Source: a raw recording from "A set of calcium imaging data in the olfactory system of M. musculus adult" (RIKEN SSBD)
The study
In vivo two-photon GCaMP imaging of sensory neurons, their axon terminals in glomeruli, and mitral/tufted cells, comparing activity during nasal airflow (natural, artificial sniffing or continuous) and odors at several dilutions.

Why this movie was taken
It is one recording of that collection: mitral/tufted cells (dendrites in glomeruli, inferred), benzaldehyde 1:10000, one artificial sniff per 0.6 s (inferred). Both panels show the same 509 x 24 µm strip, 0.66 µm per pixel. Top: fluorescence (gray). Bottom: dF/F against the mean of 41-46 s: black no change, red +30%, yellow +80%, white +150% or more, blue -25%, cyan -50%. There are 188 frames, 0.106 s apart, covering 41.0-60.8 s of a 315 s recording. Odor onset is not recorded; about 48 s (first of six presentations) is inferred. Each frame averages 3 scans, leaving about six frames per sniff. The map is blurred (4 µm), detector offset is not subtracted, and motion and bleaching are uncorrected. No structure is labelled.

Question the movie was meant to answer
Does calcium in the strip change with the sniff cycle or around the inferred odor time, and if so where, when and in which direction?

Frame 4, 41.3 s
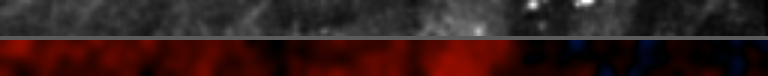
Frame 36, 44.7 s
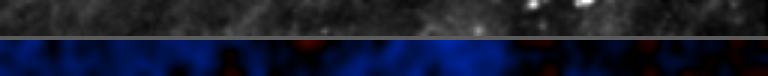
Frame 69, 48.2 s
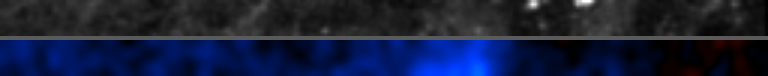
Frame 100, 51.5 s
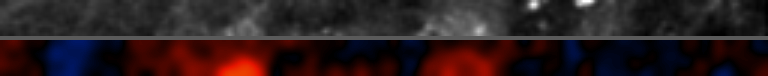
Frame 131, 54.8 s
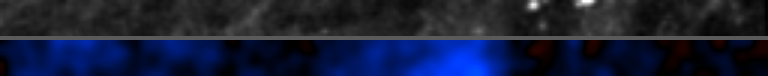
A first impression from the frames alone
The order of recruitment reverses: the domain that leads each sniff is among the last to respond to odor. Seen: before odor the domain has the largest sniff swing, and the far-side tissue follows it slightly later and more weakly. At 48.8 s the order flips. The far patch and the patch past the bright spots are already about 40% above mean, while the domain's core and small spot are still about 25-30% below. The domain joins only from about 48.9-49.0 s, when its next airflow peak is due. Inference: airflow and odor probably reach these glomeruli through different sensory inputs with different timing. The domain may be mechanically or airflow driven and respond to odor only in its own sniff phase, while the odor-tuned glomeruli respond as soon as odor arrives. Simply lower odor affinity in the domain is an alternative.

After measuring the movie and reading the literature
Odor recruitment order differs from sniff order
In one odor presentation, a patch of mouse olfactory bulb that is usually first to brighten with each puff of air was one of the slower patches to brighten with odor, but it was also slow when air flowed steadily, so the sniff rhythm is not needed for the delay.

What cannot be tested comes first. Each movie shows one of six odor presentations, without airflow or odor traces, so whether the order recurs or depends on odor phase is unknown.

Before odor, every patch studied follows the 0.6 s sniff. The domain swings most and leads four of five other patches in 12 of 12 sniffs, about 54 ms ahead of the far patch; over the diagonal patch it leads in only 10 of 12, and in 8 of 14 after odor. So the first reader's lead is real for four of five.

Odor responses begin in frame 75 (48.84 s). The far and right patches are about 25% above mean while the domain's core is below it. But this is the domain's sniff trough. At -0.05 the domain is above 25 of 25 odor-free frames at that phase, so it has already started. The spot is borderline. What remains is a slower rise: at half-rise the domain is later than 4 of 5 patches, by 60-90 ms after the far patch, the spot by 106-147 ms. At 20% rise the domain is not reliably late: 2 or 4 of 5 depending on correction.

If the sniff cycle caused the delay, continuous air should remove it. It does not: the domain is later than the same 4 of 5 patches, by 45 ms, and the spot is later than 5 of 5, by 76 ms. Along the strip, odor timing is similar in the two movies (rank correlation 0.59-0.83), while sniff lag hardly relates to subtracted odor timing. The middle patch is late too, without leading sniffs.

Evidence the other way: the lag is larger with sniffs, and shifting the frame sampling cannot explain that. Raw odor timing also relates negatively to sniff lag (-0.44). Yet an excess of about 30 ms appears in the middle and diagonal patches as well, so gating specific to the domain is not shown.

Could processing create this? The dF/F map and the sniff trough create the blue look. Averaging three scans limits timing to 106 ms, so all lags here are interpolated and are about one frame or less. Choosing one presentation could create or hide a sniff-dependent part.

Seen: two orders that differ, and a slow domain in both movies. Untested: the cause and any mechanical input. Glomerulus-specific odor latency is known (PMC6397951). What is left is a comparison with airflow order in one strip, which the probable source, Iwata 2017 (named in a check, not readable), may already contain.

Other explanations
1. Sniff-phase gating of the domain (the reader's account). The needed test, several odor phases and six presentations, cannot be run: one presentation is shown. For: the lag with sniffs exceeds continuous air by 15-45 ms in the domain and 30-71 ms in the spot. Against: the domain is above 25 of 25 matched-phase frames in frame 75, and a half or more of its lag persists in continuous air. As main cause about 10%; as an added delay in the spot about 30%.
2. Display effect only: odor response added to a sniff trough. For: explains the negative sign in frame 75, and the corrected 20% onset lag is near zero. Against: half-rise lag persists after correction and in continuous air. Sole cause about 12%; contributor nearly certain.
3. Lower affinity or slower input, a version of the best explanation. Against a simple amplitude rule: in continuous air domain peak 0.87 equals the early right patch's 0.88, and peak size does not predict half-rise (rho -0.004; periodic 0.30). Other dilutions were not available.
4. Inhibition from earlier glomeruli. Compatible, untested.
5. Motion or focus change. Unlikely (under 3%): edge stays near zero and bright spots do not visibly jump; no registration was measured.

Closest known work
PMC6397951 (Homma 2019; opened, passages), the nearest opened: odor onset latencies of juxtaglomerular cells spread over about 150 ms and depend primarily on the glomerulus. Same: patch-specific odor latency of similar size. Differs: other cell type, no clean-air order. Left as new: airflow order and odor order compared in the same patches.
PMC6597857 (opened, passages): artificial inhalation, diverse mitral/tufted odor latencies; clean-air responses too rare to compare latencies.
PMC13116878 (opened): summarises Iwata 2017, airflow responses in about 50% of glomeruli at the OSN level and 80% for mitral dendrites, with OSN amplitudes varying between glomeruli. Differs: basal activity, no onset order.
PMC12236928 (opened, passages): earliest-activated glomeruli across concentrations. Differs: no clean-air order in the passages read.
PMC3027679 (opened, passages): nasal airflow gives respiratory patterns in rat M/T cells, suggested to be mechanosensory. Differs: no glomerular order.
PMC6325545 (opened, passages): M/T latency depends on sniff duration. Differs: no airflow-against-odor order.
Iwata 2017 (no PMC id, not opened): probably closest of all.

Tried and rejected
No odor response in the domain at 48.8 s: rejected, above 25 of 25 matched-phase frames and above all 72 held-out residuals. Delay absent in continuous air: rejected. Reversal tied to sniff lead across columns: raw -0.44, subtracted -0.12. Clipping: rejected with the gray panel. Frame-sampling phase as cause of the extra lag with sniffs: not sufficient at half-rise. A late earliest onset of the domain: not robust, as with multiplicative correction at 20% rise it is later than only 2 of 5 patches. Not testable: six presentations, other odor phases, stimulus traces, raw 28 Hz scans. The second pulse was not used for order because the domain has no clear second rise after subtraction.

